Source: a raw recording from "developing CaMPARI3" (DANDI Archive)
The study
CaMPARI is a fluorescent calcium sensor that violet light converts permanently from green to red while calcium is high. Its fluorescence also dims reversibly on binding calcium, the opposite sign to GCaMP. The authors compared CaMPARI1 and candidate variants in living mouse visual cortex.

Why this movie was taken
It is one of many recordings made to compare variants. Mouse phpV18-2 (P60) expresses CaMPARI1 variant 18 from a retro-orbitally injected PHP.N-capsid virus. Two-photon imaging at 950 nm, 110 µm deep, during visual stimulation of unstored type and timing; no violet light is stated for this clip. Left: fluorescence, fixed contrast. Right: same area, fall below each pixel's 85th percentile in noise units, so dimming is white. The clip runs 0 to 59.6 s, 150 frames 0.4 s apart, each averaging 12 raw frames, with smoothing in time and space. It is a 172 x 172 pixel crop of a 512 x 512 field, enlarged twofold; crop and excerpt were chosen using the authors' traces, not at random. Scale is unknown. Motion and bleaching are uncorrected; noise mottle, movement, stray light or vessel shadows may appear on the right.

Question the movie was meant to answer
Does the sensor's fluorescence change during the recording, and if so where, when and for how long?

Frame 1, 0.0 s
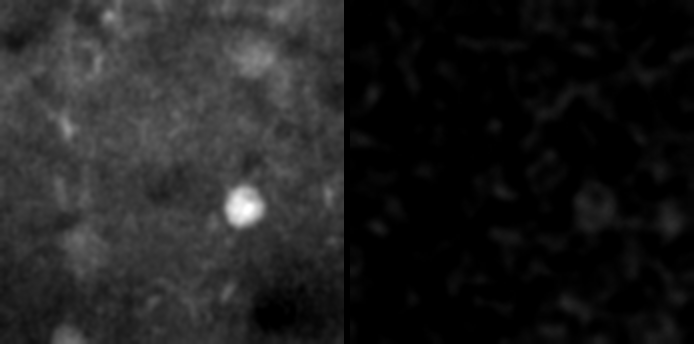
This is the upper cortex of a living mouse, where neurons carrying CaMPARI1 variant 18 sit in a felt of dendrites and axons, the neuropil. When a neuron spikes, voltage-gated channels let calcium into the soma and dendrites, and pumps and buffers then clear it, typically over hundreds of milliseconds to seconds. In CaMPARI, calcium draws calmodulin onto its target peptide, which distorts the fused Eos-type fluorescent protein and dims its green form until calcium leaves. With no violet light stated, the clip should probe this reversible dimming rather than permanent conversion, so an active cell should darken on the left and turn white on the right.

One compact soma is far brighter than its surroundings, so it probably holds much more sensor or lies best in focus. Fainter, blurred somata and short process-like pieces lie in diffuse neuropil fluorescence; the dark patches are probably vessels or unlabelled cells.

The bright cell now seems near its resting calcium level: it is strongly fluorescent, and its dimming signal is only a faint, uneven ring. That ring could be slight calcium, but a small shift of such a bright edge would look similar. Similar weak mottle elsewhere gives no evidence of coordinated activity yet.

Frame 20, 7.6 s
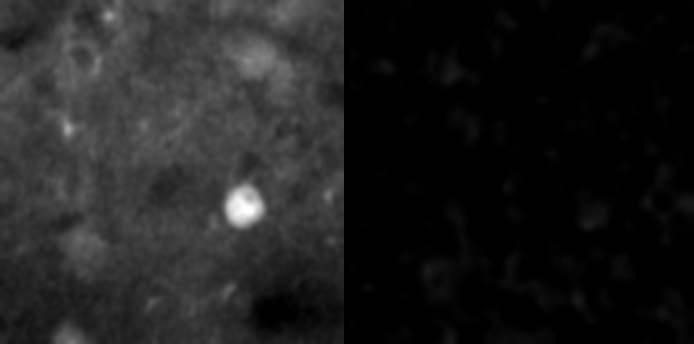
The bright neuron probably starts with a small calcium load that it clears by about 4 s. Its dimming signal covers much of the soma around 2.4 s and stands well above the surrounding mottle, then all but disappears from about 4 to 5 s while the soma brightens by roughly 4%. The tissue around it brightens by only about 1%, so a change in light explains little of this. A rim-only pattern would suggest sideways movement, whereas a signal filling the soma fits a modest calcium rise, perhaps from a few spikes that pumps then cleared. It is small enough, however, that a slight focus shift could add to it. A weaker trace returns around 6.4 to 7.2 s. The other somata and the neuropil show no shared dimming, so there is no sign of a population response.

One fainter cell shows a fluorescent ring around a dark centre, probably cytoplasm around a nucleus that excludes the sensor. The bright soma looks filled, perhaps because of heavy expression or because the focal plane misses most of its nucleus.

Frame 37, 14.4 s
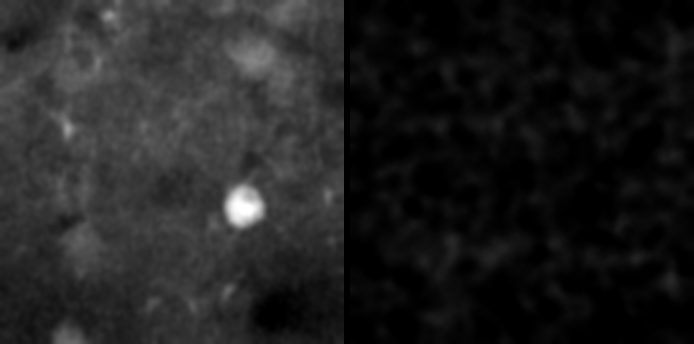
The bright neuron probably carried another small calcium load and cleared it. Its dimming patch persisted at about 8.8 to 10.4 s, covering much of the soma rather than a rim, and faded by about 11 s; the soma dimmed by about 2% and then regained it. Lasting a few seconds in the same cell, this fits a few spikes better than random mottle does, although a change this small could also come from slow focus drift.

The surrounding tissue then behaves differently: its dimming signal almost vanishes at 12 to 13.2 s, then returns as a faint mesh across nearly the whole field at 14.4 s. The bright soma is not spared. It shows little dimming signal because it had been at its brightest, but it loses about 3% of its fluorescence, the same fraction as the field. Weak synchronous input could dim the sensor in many axons and dendrites together, but a fall shared equally by tissue and soma is explained more simply by a change in excitation or light collection. No individual cell stands out, so this is not yet a population response.

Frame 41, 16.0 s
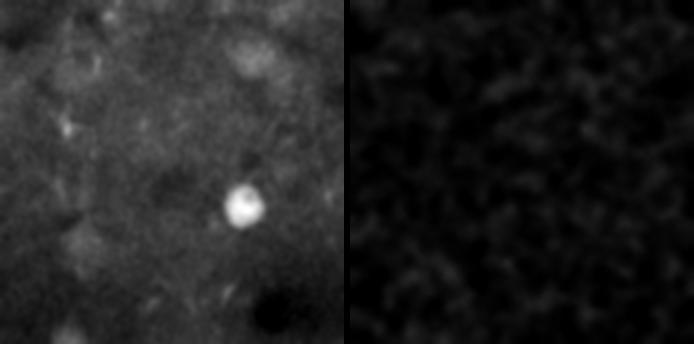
The neurons show no cell-specific calcium response over this interval. The neuropil mesh weakens by about 15.2 s, then strengthens by 16.0 s to its strongest yet, in a different arrangement. By then the tissue has lost about 4% of its fluorescence since 13 s, and the bright soma has lost about 5%, with a faint dimming signal of its own that is little stronger than the mesh around it.

Dendrites and axons driven by synaptic input should dim more in some places than others, and an active cell should dim more than its surroundings. Here bright and dim tissue lose nearly the same fraction, and the bright neuron falls with them. A small change in excitation or light collection across the field therefore explains this better than calcium, and the shifting fine pattern is probably noise riding on it. Light added evenly by the stimulus would shift dim and bright tissue by equal amounts, so stray light fits poorly.

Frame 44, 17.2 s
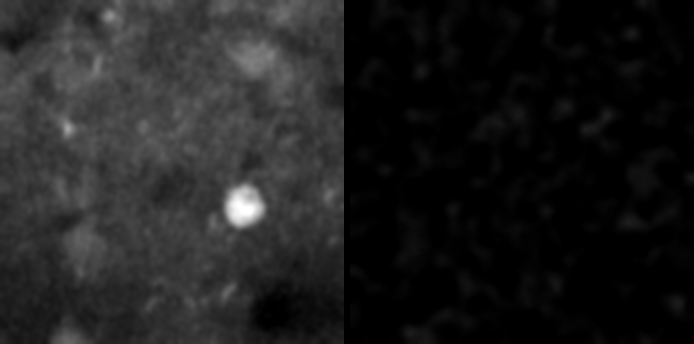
The tissue returns close to its undimmed level: the dimming mesh is still widespread at 16.4 s, thins at 16.8 s and is much weaker by 17.2 s. It fades almost everywhere together, as it appeared. A weak calcium load in many axons and dendrites, cleared over a few seconds, could do this, and neuropil activity in mouse visual cortex is known to be coherent over at least 200 µm (PMC5519560). The bright neuron, however, follows the same course: its faint dimming signal persists through 16.8 s and is gone by about 17.2 to 17.6 s, while it regains fluorescence along with the field. A rise and fall shared in proportion by soma and neuropil still points to excitation or light collection rather than activity.

The bright neuron therefore shows no response of its own. One small spot in the neuropil above it outlasts its surroundings, but it matches no visible soma or process, and smoothing in time could prolong noise this way.

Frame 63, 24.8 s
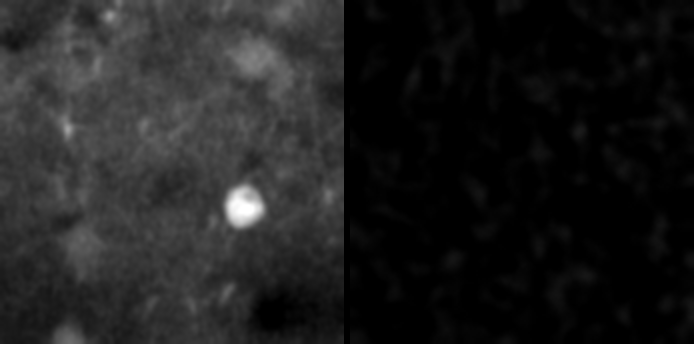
The neurons show no detectable calcium response of their own over these seven seconds. The bright cell stays strongly fluorescent with no dimming patch over its soma, so it probably remains near resting calcium, and the fainter somata do not dim either. That does not prove silence: isolated spikes might admit too little calcium to dim this variant above the noise, especially after averaging and smoothing.

The field's weak dimming almost disappears around 20.8 s and returns faintly by 22.4 s, in patches that keep rearranging and follow no soma or process. The tissue and the bright soma lose similar small fractions, about 2 to 3%, so this flicker again looks more like a shared change in excitation or light collection than synaptic input.

The dim pocket in the bright soma stays visible throughout without any dimming signal of its own, so it is more likely structure, perhaps nucleus, than local calcium.

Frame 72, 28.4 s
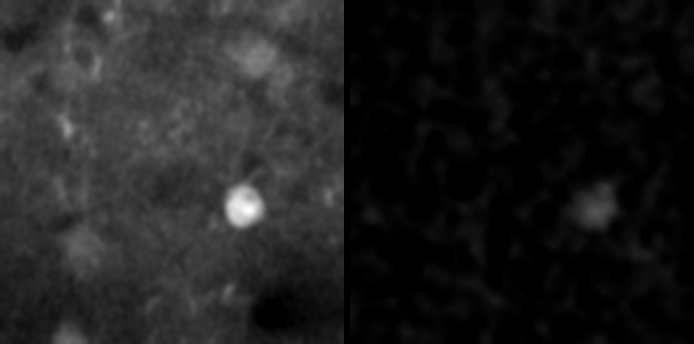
The bright neuron now gives its first clear dimming response, most likely because a burst of spikes is loading its soma with calcium. A hint appears over the cell at about 26.4 to 27.2 s, is unmistakable by 28.0 s and is stronger still at 28.4 s, while the soma itself looks slightly less bright. A build-up over one to two seconds fits calcium accumulating across repeated spikes and the sensor binding it, although smoothing in time also slows the apparent onset.

The dimming fills the soma rather than outlining it, which argues against a simple sideways shift. A small extension at its upper edge lies near a thin process, perhaps a proximal dendrite sharing the load. The other somata and the neuropil show no matching rise, so this looks like one cell's activity rather than a population response. The fainter cell's ring looks sharper, however, so a focus change could contribute; recovery would help separate the two.

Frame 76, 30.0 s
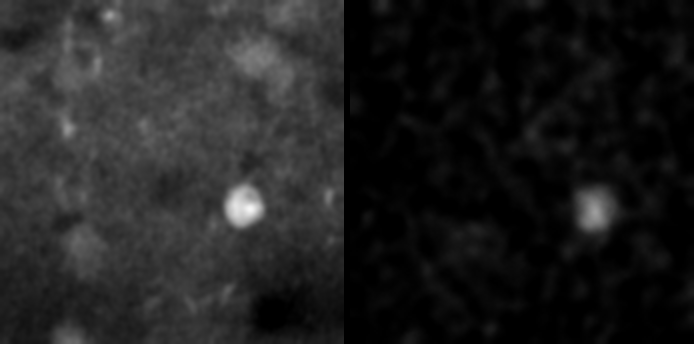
The bright neuron's calcium load is probably still growing, with entry outpacing clearance. Its dimming signal changes little from 28.4 to 29.2 s, then climbs faster through 29.6 s to its strongest level yet at 30.0 s, while the soma becomes slightly less bright. A plateau followed by a steeper rise would fit renewed or faster spiking adding calcium before pumps cleared the first load, though smoothing hides individual bursts.

The dimming becomes compact and strongest near the soma's centre, as expected if most of its sensor is binding calcium. The small upper extension disappears, so my suggestion of a dendrite sharing the load looks weaker.

The fainter cell's ring keeps its contrast through 30.0 s, so there is little sign that a focus shift is producing the latest rise. The neuropil mesh strengthens only slightly, and no other soma clearly responds.

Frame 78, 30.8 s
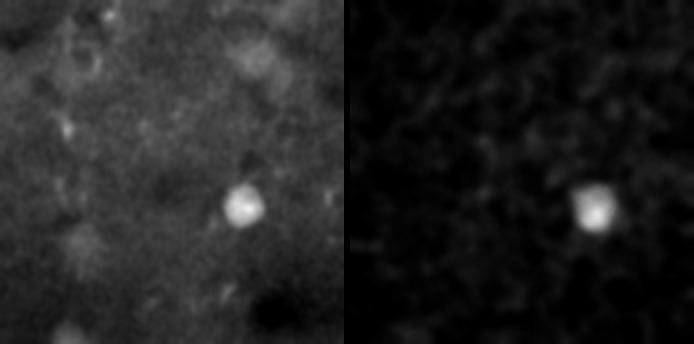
The bright neuron's calcium is probably still rising, as continued spiking brings it in faster than pumps and buffers can clear it. Its dimming signal climbs steadily from 30.0 through 30.4 to 30.8 s, reaching its strongest level yet with no sign of a plateau. Some four seconds after the first hint, this looks more like sustained firing than one brief burst, although slow calcium release from the sensor and smoothing in time would both stretch the response.

The dimming now fills nearly the whole soma and peaks in its lower half. That need not mean a local calcium source, since uneven sensor or slight movement could shift the peak.

The faint mesh also spreads across much of the field by 30.8 s, nearly as strongly as at 16.0 s, and the tissue loses about 1 to 2% of its fluorescence. That shared fall adds a little to the soma's, but the soma loses several times more, so most of its dimming is its own. The fainter cell's ring stays sharp, which argues against a focus shift. No other soma stands out from the mesh.

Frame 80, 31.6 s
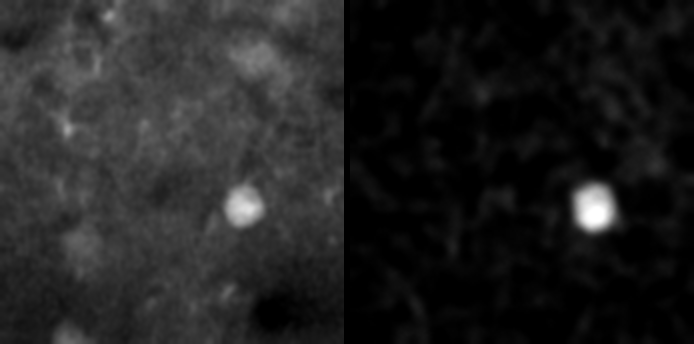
The bright neuron keeps gaining calcium, or at least its sensor keeps binding it, so firing has probably continued about five seconds after the first hint. Its dimming signal strengthens at each step from 30.8 to 31.6 s, and the soma has now lost nearly a fifth of its fluorescence while keeping its outline and position. That makes real sensor dimming more convincing than sideways movement. The signal's lower half has reached the top of the display range, so a further rise there would be hidden.

The peak stays in the same lower part of the soma, which makes my earlier idea of a shift moving it less likely. This part also holds the brightest fluorescence, so more sensor there probably gives a larger drop relative to noise, without needing a local calcium source.

The field-wide mesh thins over the same interval while the soma goes on dimming, so the cell's response is separate from it. What remains is strongest above the bright cell, over and around a blurred soma there. That soma dims little more than the tissue beside it, so it does not yet count as a second responder, and no recovery has begun.

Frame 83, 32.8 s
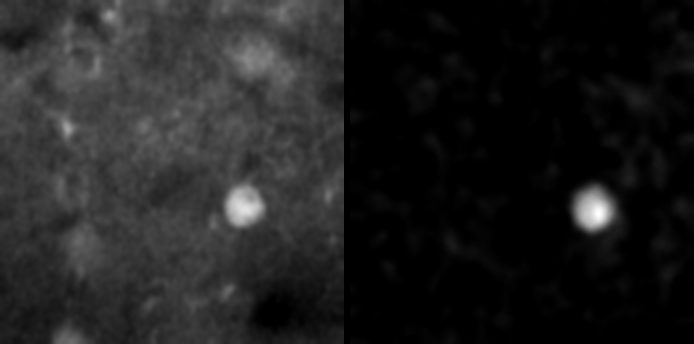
The bright neuron has probably passed its calcium peak, with clearance starting to outpace entry as its firing slows. Its dimming signal grows slightly to about 32.0 s, eases by 32.4 s and is clearly weaker by 32.8 s, while the soma regains a little brightness. This first recovery, after a rise of more than five seconds, supports reversible calcium binding and fits bleaching poorly. Display saturation hides the exact peak, and most of the soma is still dimmed, so its calcium remains well above the earlier level.

The strongest dimming shrinks from the lower half of the soma to a spot toward one side. Part of that change is simply the saturated area shrinking as the signal falls. The surrounding tissue regains less than 1% of its fluorescence while the soma regains about 4%, so the recovery belongs mainly to the cell.

The neuropil mottle thins, and no other soma responds.

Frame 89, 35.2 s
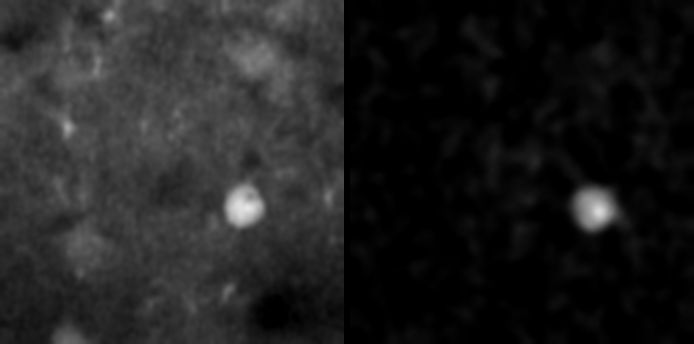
The bright neuron is clearing only a small part of its calcium load, as if weaker firing continues while pumps and buffers bring the level down. Its dimming signal eases to about 33.2 s, rebounds at 34.0 to 34.4 s, then slips back by 34.8 to 35.2 s to about the level of 33.2 s. By then the soma has regained only about a quarter of the fluorescence it had lost. A few extra spikes could cause the rebound, although it is small enough for noise to explain. The shallow recovery may reflect calcium leaving the sensor slowly as well as continued entry; purified CaMPARI1 releases calcium with a time constant of about 3.4 s (PMC6202339), but the rate for this variant is not given.

The strongest dimming stays toward the same side of the soma throughout, so it probably reflects lasting cell structure or sensor distribution. By 35.2 s faint streaks adjoin the soma, but they are no stronger than nearby mottle and do not establish dendritic calcium.

The blurred soma above the bright cell dims by about 3% from 33.2 to 35 s. That could be a small load, but other faint cells drift by nearly as much, so it remains doubtful.

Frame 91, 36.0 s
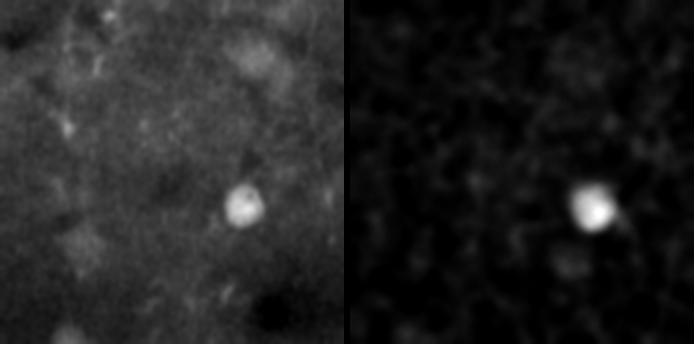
The bright neuron has possibly started firing again, adding calcium before the first load was cleared. Its dimming signal turns upward after 35.2 s, rises at 35.6 s and by 36.0 s fills the soma strongly, while the soma loses some brightness. The whole field dims by about 1.5% over the same moments, though, and the mesh becomes as strong as at 16.0 s, so roughly half of the soma's new fall is shared with the tissue. A second load is likely only if the soma stays dimmed once the mesh fades. The peak stays on the same side and again reaches the top of the display range, so movement is an unlikely cause.

I would revise my last note about the streaks: the upper one fades, but the lower one stays attached to the soma and strengthens slightly with it. It could be a proximal dendrite sharing the load, although no clear process shows there in the fluorescence.

A roughly soma-sized dimming patch appears below the cell by 36.0 s and is the strongest dimming so far outside the bright soma. It might be a weakly labelled or out-of-focus neuron joining in, but no distinct cell is visible there and the surrounding mesh also strengthens, so it needs to persist to count.

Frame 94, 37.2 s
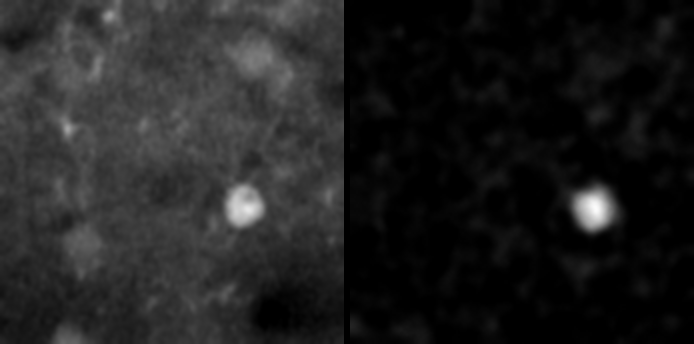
The bright neuron's second calcium load probably crests and begins to clear, as renewed firing slows and pumps catch up. Its dimming signal strengthens slightly at 36.4 s, stays near the top of the display range through 36.8 s and eases by 37.2 s. The field-wide mesh is already thinning from 36.4 s, so the soma's continued dimming shows that part of this second rise belongs to the cell itself. It is a smaller rise than the first. Almost the whole soma is still strongly dimmed, so this is only the start of a possible recovery, and a pause before more firing would look the same.

The strongest dimming moves from one side to the soma's centre, so my view that it marks lasting cell structure looks weaker; slight movement or focus drift could shift it.

The lower streak fades while the soma stays dimmed. Thin dendrites generally clear calcium faster than somata, so a dendrite remains possible, but no process is visible there to support it. The patch below the cell also weakens toward the level of the mottle by 37.2 s, so a second responding neuron remains unconfirmed.

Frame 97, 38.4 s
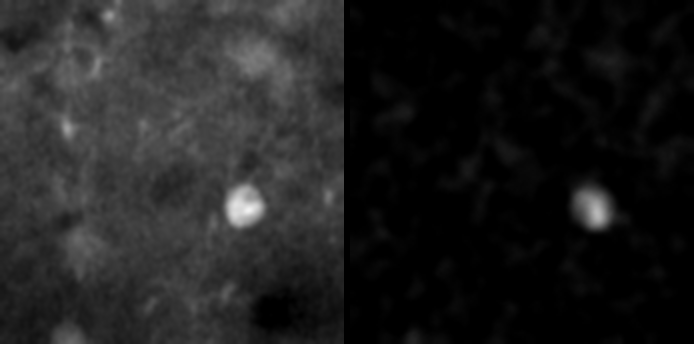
The bright neuron is now clearing its second calcium load, so the easing at 37.2 s was probably the start of a real recovery as firing slowed. Its dimming signal falls most between 37.2 and 37.6 s, drops less by 38.0 s and changes little by 38.4 s, while the soma visibly regains brightness. A fall that slows fits pumps and buffers removing calcium quickly at first, then either weak continued firing or slow calcium release from the sensor holding the remainder. Most of the soma is still dimmed, so it has not yet returned to its early resting level.

The strongest dimming moves from the soma's centre back to its lower side, where it sat during the first recovery. Lasting cell structure or uneven sensor therefore regains some support, although slight movement remains possible. A faint extension beside that part at 38.4 s matches no clear process.

The patch below the cell has sunk into the mottle, so the case for a second responding neuron there weakens. The blurred soma above the bright cell keeps a faint dimming patch, about 3%, while the mesh around it thins. A small load in that cell is possible, but the change is too near the drift of other faint cells to be sure.

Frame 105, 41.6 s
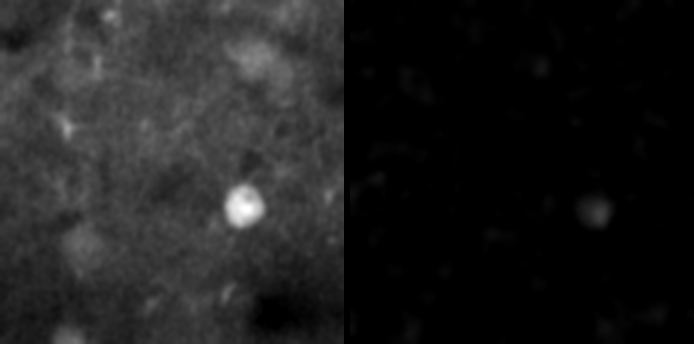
The bright neuron clears most of its remaining calcium and approaches its early resting level, probably because its firing has nearly stopped and pumps can now outpace entry. Its dimming signal falls slowly from 38.4 to 40.4 s, then drops faster to a weak patch by 41.2 s and is fainter still at 41.6 s, while the soma brightens to nearly its early level. This recovery, about 15 s after the first hint, is the best evidence yet that the dimming was reversible calcium binding rather than bleaching.

I would revise my last note: slow calcium release from the sensor alone should give a fall that keeps slowing, so the later speed-up favours weak firing that held calcium up and then ceased.

The neuropil mottle also nearly vanishes by 41.2 s, so a small field-wide brightening contributes to that drop, though it accounts for only about a quarter of it. The faint dimming of the blurred soma above fades over the same seconds, and no other soma responds.

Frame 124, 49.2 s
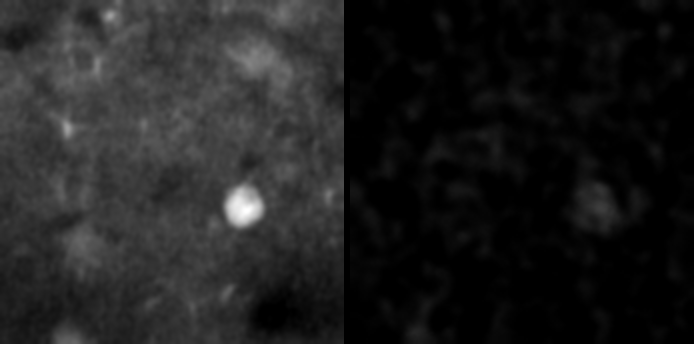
The bright neuron finishes clearing its first large calcium load, rests briefly, then probably takes on a smaller one. The dimming signal over its soma is nearly gone by 42.4 to 42.8 s and absent at 44.8 to 45.6 s, while the soma is fully bright. Faint neuropil mottle comes back at 42.8 s without it, so the field-wide change at 41.6 s does not explain this recovery. Complete reversal makes bleaching or permanent conversion very unlikely as the source of the dimming.

A weaker patch then builds over the soma from about 46.4 s, is plain by 47.2 s and persists to 49.2 s. The soma loses about 8% of its fluorescence from 45.6 to 49.2 s while the surrounding tissue loses about 2%, so most of this fall belongs to the cell. It resembles the early part of the large response at about 28 s, and a modest bout of spikes is the likeliest cause. The neuropil mesh strengthens too, and the patch spills slightly past the soma's outline, so a shared light change or slight focus shift may add to it. No other soma clearly responds.

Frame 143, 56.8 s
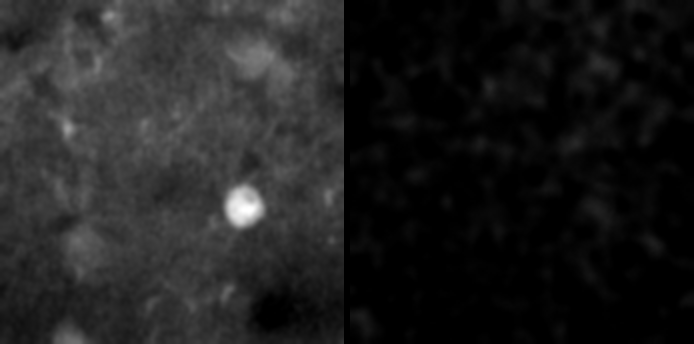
The bright neuron's smaller calcium load peaks at about 49.6 to 50.0 s and then clears. The dimming signal over its soma reaches about the strength it had at 28.4 s, and the soma is then about 9% below its brightness at 45.6 s, while the field has lost about 2%. By 50.4 s the patch draws in to the lower, sensor-rich part of the soma and weakens; it is nearly gone by 51.6 s and absent from 52.4 s, when the soma is bright again. A second dimming of the same cell, lasting about five seconds and again reversing, is best explained by a shorter or weaker bout of spikes. The neuropil mesh rises and falls alongside it, so a small part is probably a shared change in light or focus.

The soma then stays bright with little or no dimming signal from about 52.4 to 56.0 s, so its firing has probably stopped or is too sparse to detect. The mesh creeps back from 54.4 s and is strongest above the bright cell at 56.8 s, where it overlies the blurred soma. A faint patch also begins to form over the bright cell then. Both are weak, and the clip so far cannot separate small calcium loads from drift.

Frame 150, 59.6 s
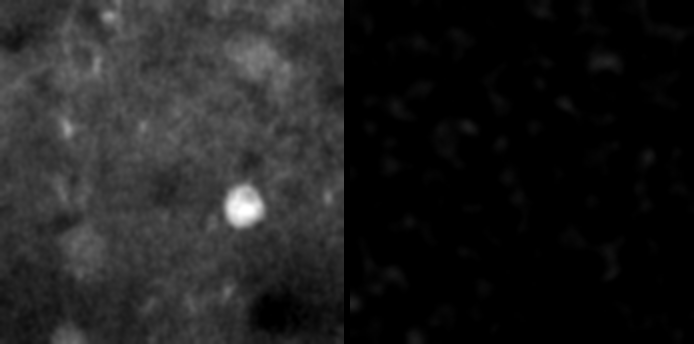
The bright neuron ends the recording close to resting calcium. A faint dimming patch gathers over its soma at 56.8 to 57.6 s and is almost gone by 58.8 s; the soma loses about 3% of its fluorescence and regains it. The surrounding tissue hardly changes brightness as the patch forms, so a few spikes are possible, but a change this small could also be slight focus drift.

By 59.2 to 59.6 s a weak patch remains over the blurred soma above the bright cell, after the mesh has thinned around it. A small calcium load there is possible, but slow drift would also lower its fluorescence, and the clip ends before recovery could be checked.

Over the minute, the bright neuron gives one large reversible dimming from about 26 to 42.8 s, with a first crest and a smaller second one, and a weaker one from about 46.4 to 51.6 s. The first probably reflects prolonged or repeated firing whose calcium summed before being cleared, and the second a lesser bout. Without stimulus timing, the movie cannot show whether vision drove either.

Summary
Spikes let calcium into a cortical neuron through voltage-gated channels. The calcium drives calmodulin onto its target peptide in CaMPARI and dims the green fluorescence until pumps and buffers clear it. One heavily labelled neuron stayed near resting calcium for the first 26 s, apart from small early dimmings of a few percent in the first 3 s and at about 9 to 10.4 s. Its soma then began to dim at about 26 s, clearly by 28.0 s, and reached a first crest near 32.0 s, having lost about 18% of its recorded fluorescence, probably as continued firing outpaced clearance. It regained only about a quarter of that by 35.2 s, reached a smaller second crest at about 36.4 to 36.8 s, then recovered until the dimming was nearly gone by 42.8 s. The simplest reading is prolonged or repeated firing whose calcium summed. After a brief rest the same cell dimmed again, by about 9%, from 46.4 to 51.6 s with a peak near 50 s, probably a weaker bout, and ended near rest at 59.6 s. The whole field also flickered by a few percent, most at 14 to 17, 30.8 and 36.0 s. In the first of these the bright soma fell by the same fraction as the tissue, so a change in excitation or light collection is likelier than neuropil calcium.

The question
Yes: the sensor dims reversibly in one bright soma, strongly from about 26 to 42.8 s, roughly 16 s, and more weakly from about 46.4 to 51.6 s, roughly 5 s. The soma shows no dimming at 24.8 s, strong dimming with visibly lower fluorescence at 31.6 s, partial recovery at 38.4 s, full brightness at 45.6 s, renewed moderate dimming at 50.0 s and full brightness again at 53 s. Dimming fills a soma that keeps its position, it reverses, and it far exceeds the change in surrounding tissue, so sideways movement, bleaching or a shared light change explains it poorly. Focus drift may reshape it. The movie answers clearly for this cell but only partly for the field: a blurred soma above and a patch below the bright cell dimmed by about 3 to 7% for a few seconds around 35 to 39 s, too little to confirm. Saturation hides the exact peak, and the stimulus link is unknown.

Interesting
1. The large response lasts far longer than calcium from a few spikes usually does. Slow calcium release from the sensor could stretch it: purified CaMPARI1 releases calcium with a time constant of about 3.4 s (PMC6202339), and this variant's rate is not given. But the soma's last recovery took only about 2 s from 40.4 s, and in another recording from the same mouse a different cell dimmed and recovered within about 8 s. Prolonged or repeated firing is therefore the likelier main cause. About half of the onset of the second crest coincides with a field-wide dimming, so its size is uncertain. Simultaneous patch recording or a fast sensor of a different colour would settle this.

2. Only the brightest cell responds clearly. It may truly have been the only strongly active one, or heavy expression may make its dimming easier to detect; very high sensor levels can also buffer calcium and slow its decay. In the other recording from this mouse, a soma barely brighter than its surroundings responded clearly while the brightest did not, so high expression is not required to see a response. Comparing response rate and decay with expression across many cells, with stimulus times, would test this further.

3. Dimming is often strongest in the lower soma, beside a dim pocket in the fluorescence. That could reflect sensor-rich cytoplasm around a nucleus that excludes the sensor, or a local calcium difference. I am unsure, because the peak moved to the centre at 37.2 s and is expressed relative to noise, which favours bright places. Fast volumetric imaging with a nuclear marker and a calcium-insensitive reference would decide.

